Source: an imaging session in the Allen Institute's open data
# Inhibition in the gaps: six somatostatin cells in visual area AL

Somatostatin (Sst) interneurons are usually described as a brake that the stimulus itself applies. A picture excites nearby pyramidal cells, they recruit Sst cells, and the Sst cells inhibit their dendrites. In this small patch of the anterolateral visual area (AL), the two Sst cells most active during a visual task did their work while the screen was blank. One fired just after certain pictures vanished. The other started later in the gap, climbed until the next picture cut it off, and grew eightfold with running. That second pattern is the known signature of a different interneuron class, the VIP cells.

Both cells were silent during a continuous film. A neighbour that had ignored the pictures for an hour then produced the largest signals of the day.

These are six of the labelled cells in view, in one mouse on one day. They show what an Sst-labelled cell in AL can do, and cannot show how common each behaviour is.

## The circuit and the experiment

Other work has established that Sst cells and VIP cells, named for vasoactive intestinal peptide, inhibit each other, and that in primary visual cortex Sst cells favour high contrast and VIP cells low contrast (eLife 2020, PMC7591255). AL receives input from primary visual cortex and prefers coarse, fast-moving patterns (summarised by Matsui and Ohki 2013, PMC3779894).

The cells lay 285 µm deep, probably near the bottom of layer 2/3, in a 169-day-old male mouse. They carried the calcium indicator GCaMP6f and were imaged about 11 times a second. Activity is given as a percentage of resting fluorescence. A "response" is the rise above the fading remains of earlier activity. A trace of screen light reaching the microscope confirmed the stimulus times to about 20 ms.

The mouse stood on a running disc and watched one of eight natural pictures flash for 250 ms, followed by 500 ms of grey, over and over. It earned water by licking when the picture changed. On 172 occasions a repeat was left out. The hour of task lay between two five-minute periods of grey screen, and ten showings of a 30-second film ended the session.

The pictures were thoroughly familiar from 35 earlier sessions, but the mouse performed poorly. It licked in time for 57 of 190 changes (30%), against 3 of 27 sham changes, and often licked prematurely. It ran for 85% of the task, averaging 16 cm/s overall, and stopped about four minutes before the end.

## 1. The cells divide up the time between pictures

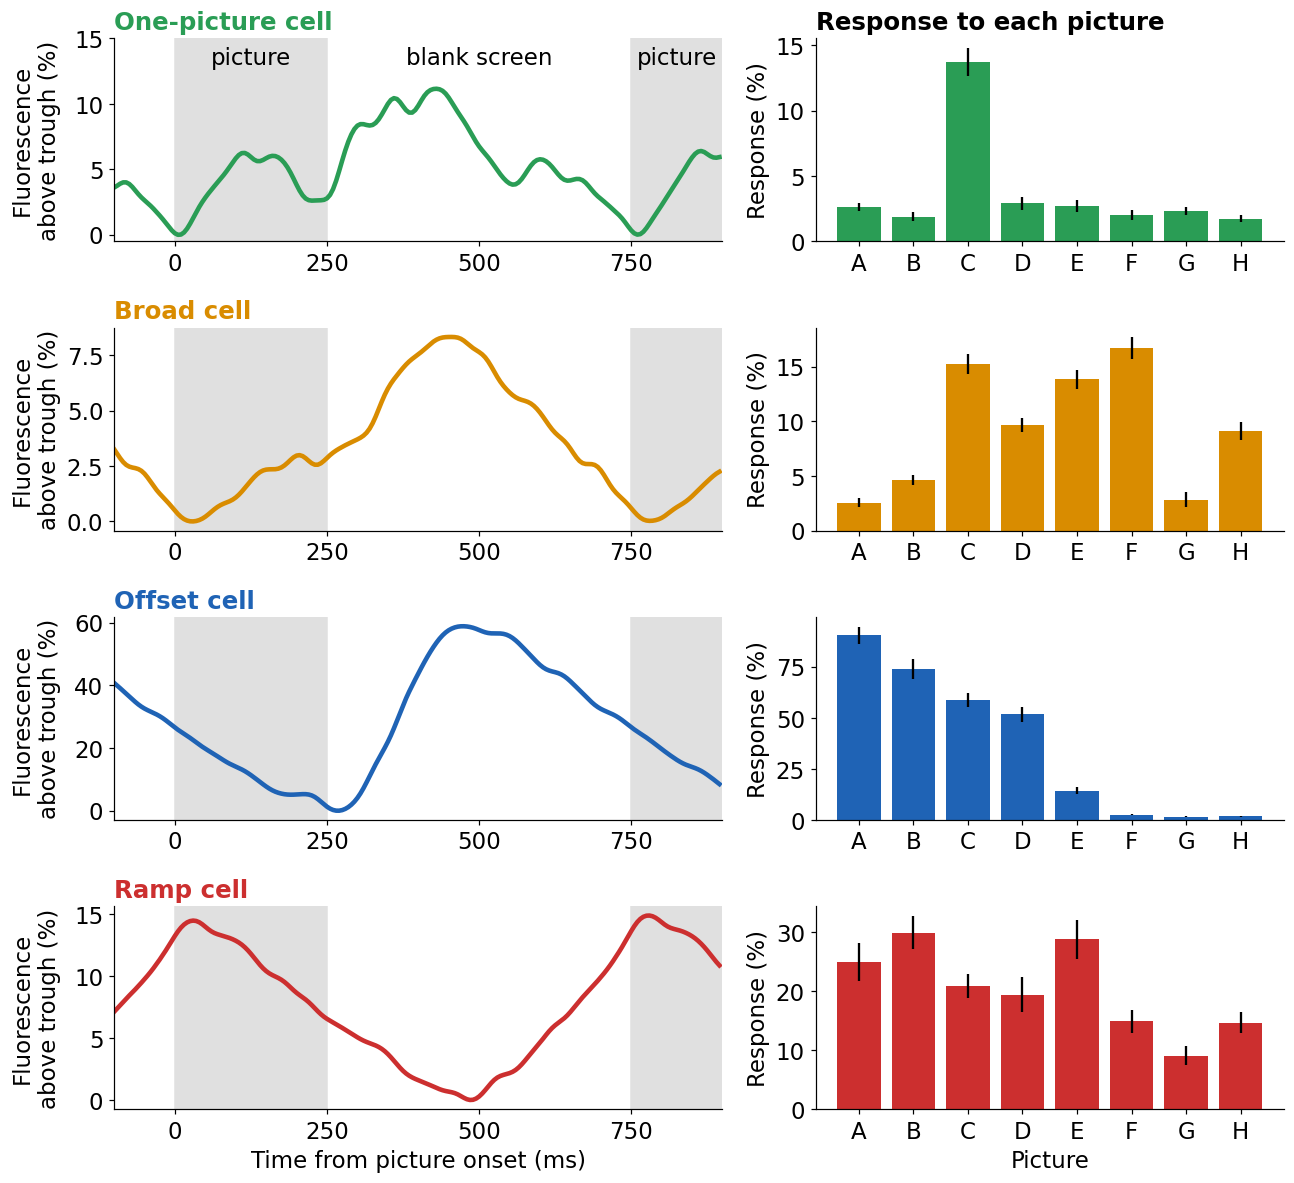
*Left: the average cycle of the four cells active in the task, using each cell's effective pictures. Right: responses to the eight pictures, lettered by the offset cell's preference. Scales differ between cells. Error bars in all figures are standard errors.*

Four of the six cells clearly followed the flashes. The "one-picture cell" and the "broad cell" began to rise within about 100 ms of picture onset, and rose again after the picture ended.

The "offset cell" did not rise during the picture at all. It began at 310 ms, about 60 ms after the picture ended, was halfway up at 370 ms and peaked at 470 ms. Its response to its four preferred pictures averaged 65%, while the surrounding tissue brightened by about 5%. An adjoining labelled cell may contribute to both signals. The "ramp cell" began at about 525 ms and peaked some 30 ms into the next picture, after which its fluorescence decayed.

Of the other two, the "film cell" did not respond to the pictures. The "quiet cell" gave only faint signals, too close to those of the surrounding tissue to interpret.

The offset cell needed a real picture. When a preferred picture was omitted, its response at the usual time was 1%, so it was not simply keeping the rhythm of the task.

Excitatory synapses onto Sst cells are known to strengthen during a train of spikes, which delays the cells' firing (Journal of Neuroscience 2023, PMC10601374). That could contribute here. But a sharp start just after the picture ends, with second rises in two neighbours at about the same moment, suggests input from excitatory cells that respond to the picture's disappearance. All pictures lasted equally long, so a fixed long delay cannot be excluded.

## 2. The cells distinguish pictures, mostly after the mouse has reacted

The offset cell sorted the pictures almost into two classes. Four gave responses of 52–90%, one gave 14%, and three gave under 3%. It responded detectably to 89% of the 2,015 flashes of its preferred four, at a threshold crossed by about 1% of the ineffective flashes. Its preferences were nearly identical in the two halves of the task (correlation 0.99).

Its neighbours chose differently. The one-picture cell gave 14% to one picture and 2–3% to the rest. The broad cell gave 9–17% to five pictures, and its best picture was one the offset cell ignored. All these preferences far exceeded those obtained by sliding the picture sequence against the activity.

Together the six cells identified the picture on 43% of single flashes in held-out stretches of the task, where chance is 12.5%. Running, pupil, eye position and brain movement together managed about 22%.

Most of the information came late. By the end of the first flash of a new picture, the cells identified it on 17% of trials, barely above chance. By 600 ms they reached 36%. The mouse had already begun to slow down 150–200 ms after the change, more than 100 ms before the offset cell started. That cell therefore cannot trigger the first reaction. The broad cell was quicker: while a new picture was still on screen, it gave about 5% to four of its effective pictures and under 1% to the rest.

The likely source of the selectivity is that each Sst cell draws on a different subset of local excitatory cells. The resulting inhibition would fall mostly on the aftermath of a picture.

## 3. One Sst-labelled cell behaves like a VIP cell

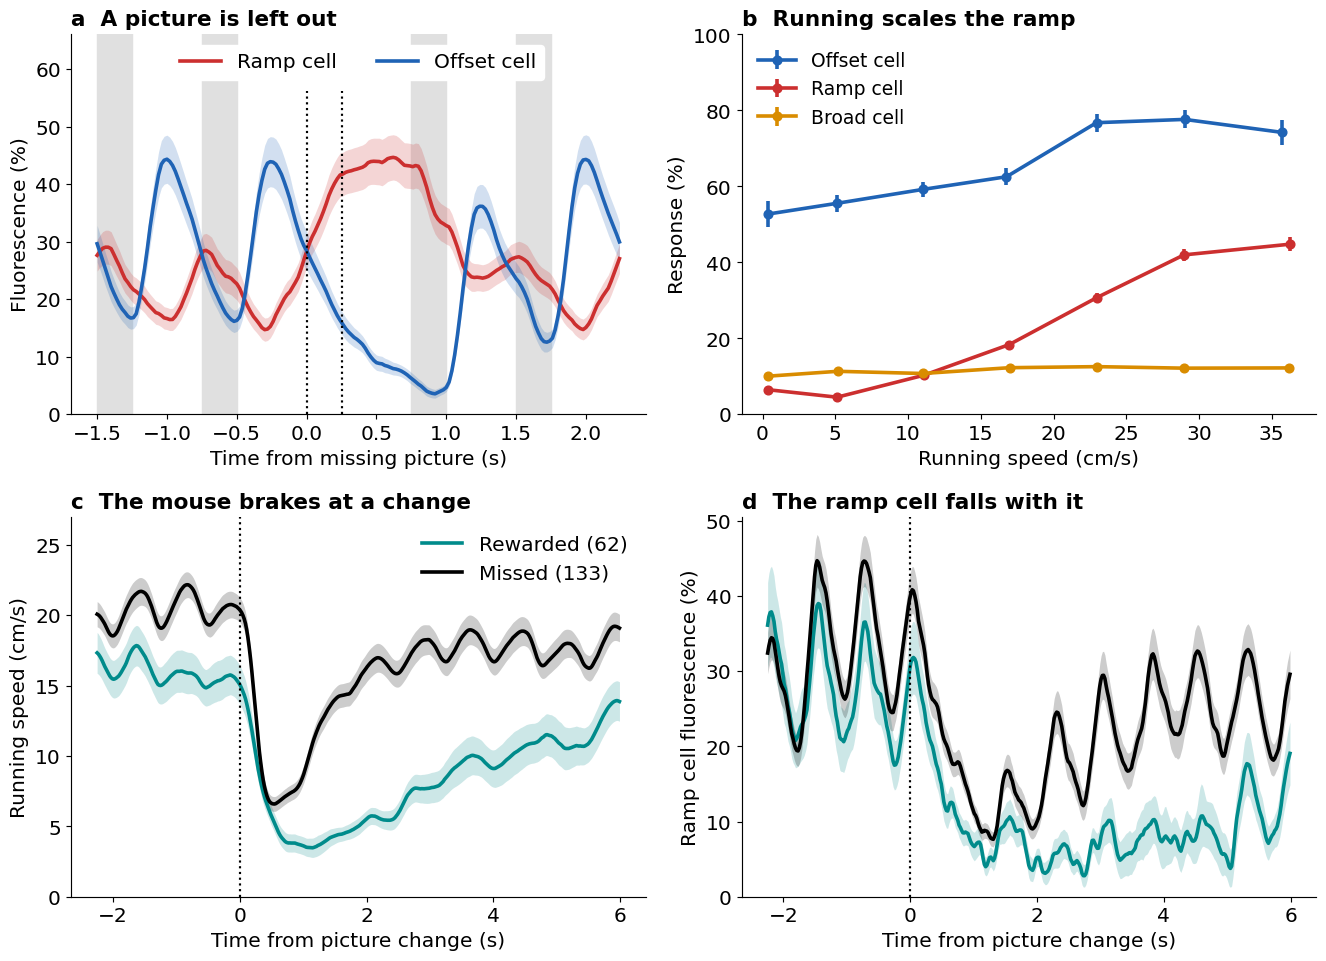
*a: activity around omitted pictures, with real pictures shaded and the missing one dotted. b: response against running speed. c, d: running and ramp-cell activity around picture changes. Rewarded changes include five with free water.*

When a picture was left out, nothing interrupted the ramp cell. It climbed for another quarter of a second and held that level until the next picture. Late in the lengthened gap it stood at 44%, against 19% at the same point of the preceding cycle, and it was higher on 69% of omissions. Running speed was unchanged, at 16 cm/s before and during. Over the same interval the broad cell fell from 11% to 3%.

Suppression by familiar pictures, ramping between them and continued activity through omissions are what Garrett and colleagues described for VIP cells in this task (2020, PMC7043888). Sst cells are mostly activated by stimuli, though a study of passively viewing mice found all cell classes represented among ramping cells (Huang and colleagues 2026, PMC13496207).

The cell also fired when nothing was due, averaging 26% in the opening grey period and 22% during the running part of the task. But omissions took it well above its level on steady grey at the same running speed, even in the task's first ten minutes (33% against 15%). This need not signal surprise, since it continued a rise already under way. The simplest reading is a spontaneously active cell that is inhibited by each picture and rebounds from about 275 ms after it ends, although anticipation could look the same. Spike recordings in the same task likewise found that cortical ramps run through omissions without a break (Science Advances 2025, PMC12094227).

The cell's identity rests on the genetic label alone. This mouse line also labels some fast-spiking interneurons, about 6–10% of labelled cells in most places examined but 2–3% in layer 2/3 of primary visual cortex (Frontiers in Neural Circuits 2013, PMC3857604).

## 4. The ramp grows with running and collapses when the picture changes

The ramp averaged 5% when the mouse moved at under 8 cm/s and 43% above 26 cm/s. Over the same range the offset cell went only from 55% to 77%, and the broad cell from 11% to 12%. The ramp cell followed speed with a lag of about 0.3 s. In held-out data, running predicted 24% of its flash-to-flash variation, and pupil size with elapsed time 3%. Brain movement predicted 12% but added nothing to running.

After a picture change the ramp collapsed, from 26% to under 5%. This looks like a change detector, but the mouse braked at changes, including the ones it "missed". On those 133 trials its speed fell from 20 to 7 cm/s. When it was running beforehand, it at least halved its speed on 79% of misses, against 12% of ordinary repeats. It evidently registered many more changes than it reported by licking.

The relation between speed and ramp on ordinary repeats predicted a ramp of 8% after changes, so braking could account for about 84% of the collapse. The change itself also seems to suppress the cell. On the 19 changes after which the mouse stayed above 14 cm/s, the ramp was only 8%, where speed, picture and elapsed time predicted 17%. Braking shifted the brain slightly, and that shift also predicts much of the collapse. But the offset cell responded fully at those moments, which argues against a general loss of focus.

The ramp cell gave no clear advance notice of a lick. Between 1.5 and 0.5 s before 306 isolated, unrewarded licks, its activity was close to that at comparable moments without licks. It dropped as the mouse slowed, reaching 13% just after the lick against 29% otherwise. Its ramp was slightly smaller before hits than before misses, but that difference disappeared once speed and time in the session were allowed for.

Running was not essential. In the final grey period the mouse barely moved, yet the cell produced 30 large transients, some above 200%.

A plausible mechanism is a movement-related excitatory drive, perhaps cholinergic, that can show itself only when visual inhibition lifts. Sst subtypes are known to differ here: putative Martinotti cells are more active during running, whereas another subtype prefers quiet, synchronised states (Nature 2022, PMC9279161).

## 5. The previous picture shapes the next response

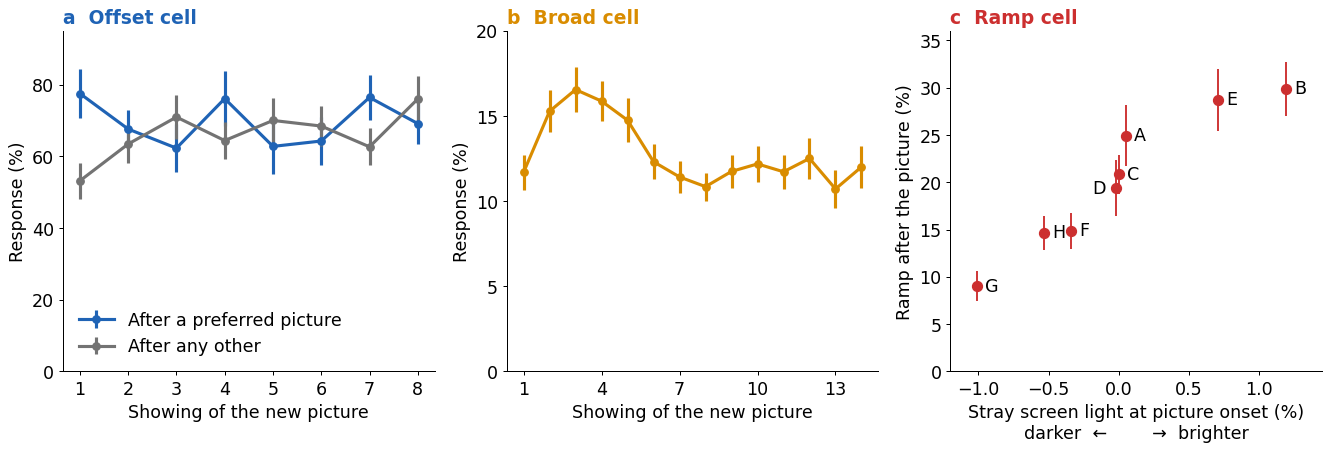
*a, b: responses on successive showings of an effective picture. c: the ramp after each picture, against the stray light that picture sent into the microscope.*

The offset cell did not tire. Its response was 67% on the second to fourth showings of a picture, 67% on the ninth to sixteenth, and 63% beyond the twentieth. When an ineffective picture took over, it fell from 61% to 2% in a single flash.

Recent activity seemed instead to prime it. Its first response to a preferred picture was 78% if the previous picture had also been a preferred one, and 53% otherwise (42 and 54 changes; p = 0.002 against shuffles). The difference had the same sign for all four pictures, survived allowance for running and pupil, and was gone by the second showing.

Synaptic facilitation or lingering depolarisation could do this. So could the indicator, which brightens more readily when calcium is already raised. One result counts against a very short-lived priming of either kind: a single omitted flash barely weakened the next response (74% to 68%, not significant).

The broad cell had a slower history. It gave 12% to the first showing, 16% to the second to fourth, and 12% by the ninth to sixteenth (p < 0.001 for the decline). The decline also occurred without reward. Fast facilitation on top of slowly adapting input is one possible cause. Neither cell favoured the changed picture over its repeats.

The ramp cell's activity depended on the picture it had just seen, ranging from 9% to 30%. Unexpectedly, this followed the stray light from each picture: the more light, the larger the later ramp (correlation 0.96 over eight pictures, 0.90 after allowing for running, pupil and eye position). The light itself cannot be the signal, since it amounted to about 1% and the difference was present while the screen was grey.

The pictures were matched in overall luminance, so the stray light presumably samples one part of the screen. My guess is that the cell rebounds harder when that region darkens on the return to grey. The ramp began at nearly the same moment after the three brightest and three darkest pictures, but rose almost twice as steeply after the brightest. This was a chance observation on eight pictures, and the spread between them was much larger in the second half of the task.

## 6. A film changes which cells are active

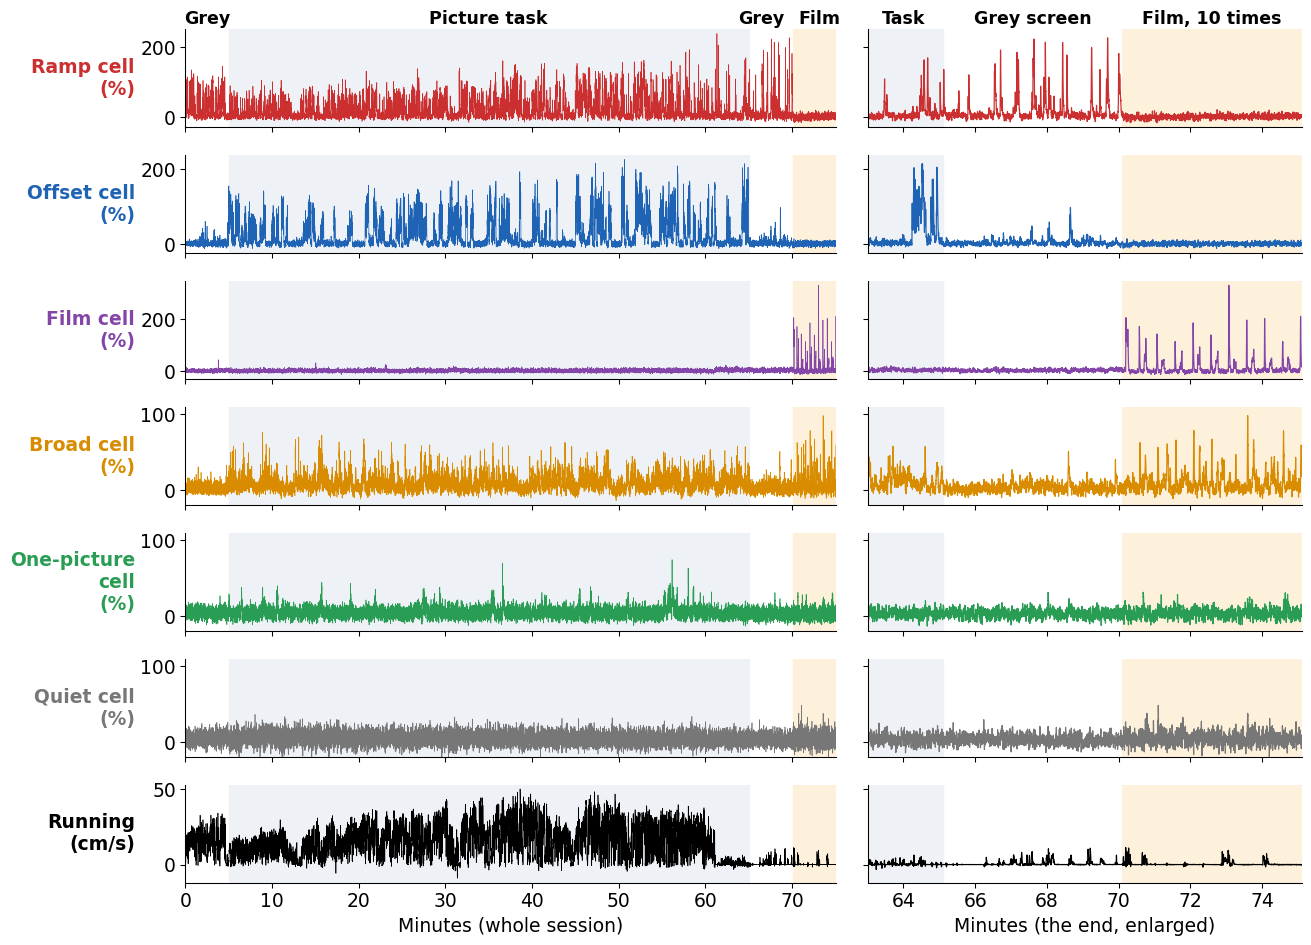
*All six cells and running speed through the session, with the last twelve minutes enlarged on the right.*

The offset and ramp cells each produced hundreds of transients above 50% during the task. Neither produced one during the five-minute film. The film cell produced none in the task and 20 during the film. It fired about 28.5 seconds into every one of the ten showings, with peaks of roughly 120–360%. Its time course on odd and even showings correlated at 0.91.

Only the broad cell responded clearly to both pictures and film, with a film reliability of 0.82. The one-picture and quiet cells followed the film weakly (0.32 and 0.22).

The mouse was nearly still during the film and its pupil was small, but that does not explain the ramp cell's silence. The mouse was also nearly still in the preceding grey period. There the cell spent 11–13% of its time above 50%, whether the pupil was small, medium or large. During the film it spent none, at any of those pupil sizes. The abrupt switch also argues against drifting focus. The offset cell's silence is less telling, because it was nearly silent on grey too, although it had still responded well to pictures after the mouse stopped running.

The film offers no blank gaps, so it would give the offset cell no disappearance to respond to and the ramp cell no release from inhibition. The film cell may need motion, as would suit AL, or some feature that none of the eight pictures contained. It may also respond to the film because the film was less familiar. This session cannot choose among these.

## 7. The cells share little beyond the stimulus and the animal's state

With the picture and behaviour accounted for, flash-to-flash correlations among the 15 pairs ran from −0.08 to 0.12. They showed no relation to the distance between cells (rank correlation 0.05), though so few pairs make that a weak test.

Measurement noise lowers these values for the faint cells, but the two strong cells were also nearly independent. On the offset cell's preferred pictures, its response and the ramp that followed correlated at 0.21, falling to 0.08 once behaviour and elapsed time were allowed for. The sign was positive, which gives no support to the idea that the offset cell's burst is what holds the ramp cell down. The one-picture and broad cells did vary together on the picture they both preferred (0.23), as expected if they share some excitatory input.

## What this suggests about the circuit

In this patch of AL, one genetic label covered at least three kinds of activity: a selective and untiring response just after a picture ends, a running-dependent activity that pictures suppress, and a response seen only during a film. An average across the cells would describe none of them.

If these cells inhibit pyramidal dendrites, as most Sst cells do, then that inhibition does not pause between familiar pictures. It passes from cells that report which picture has just gone to a cell whose activity grows with running speed, and it is still in force when the next picture arrives. No target cells were recorded, so that remains a hypothesis. Varying the lengths of the pictures and the gaps would test its first step: the offset cell should follow the end of the picture, and the ramp should start at a fixed delay after it, whenever the next picture is due.

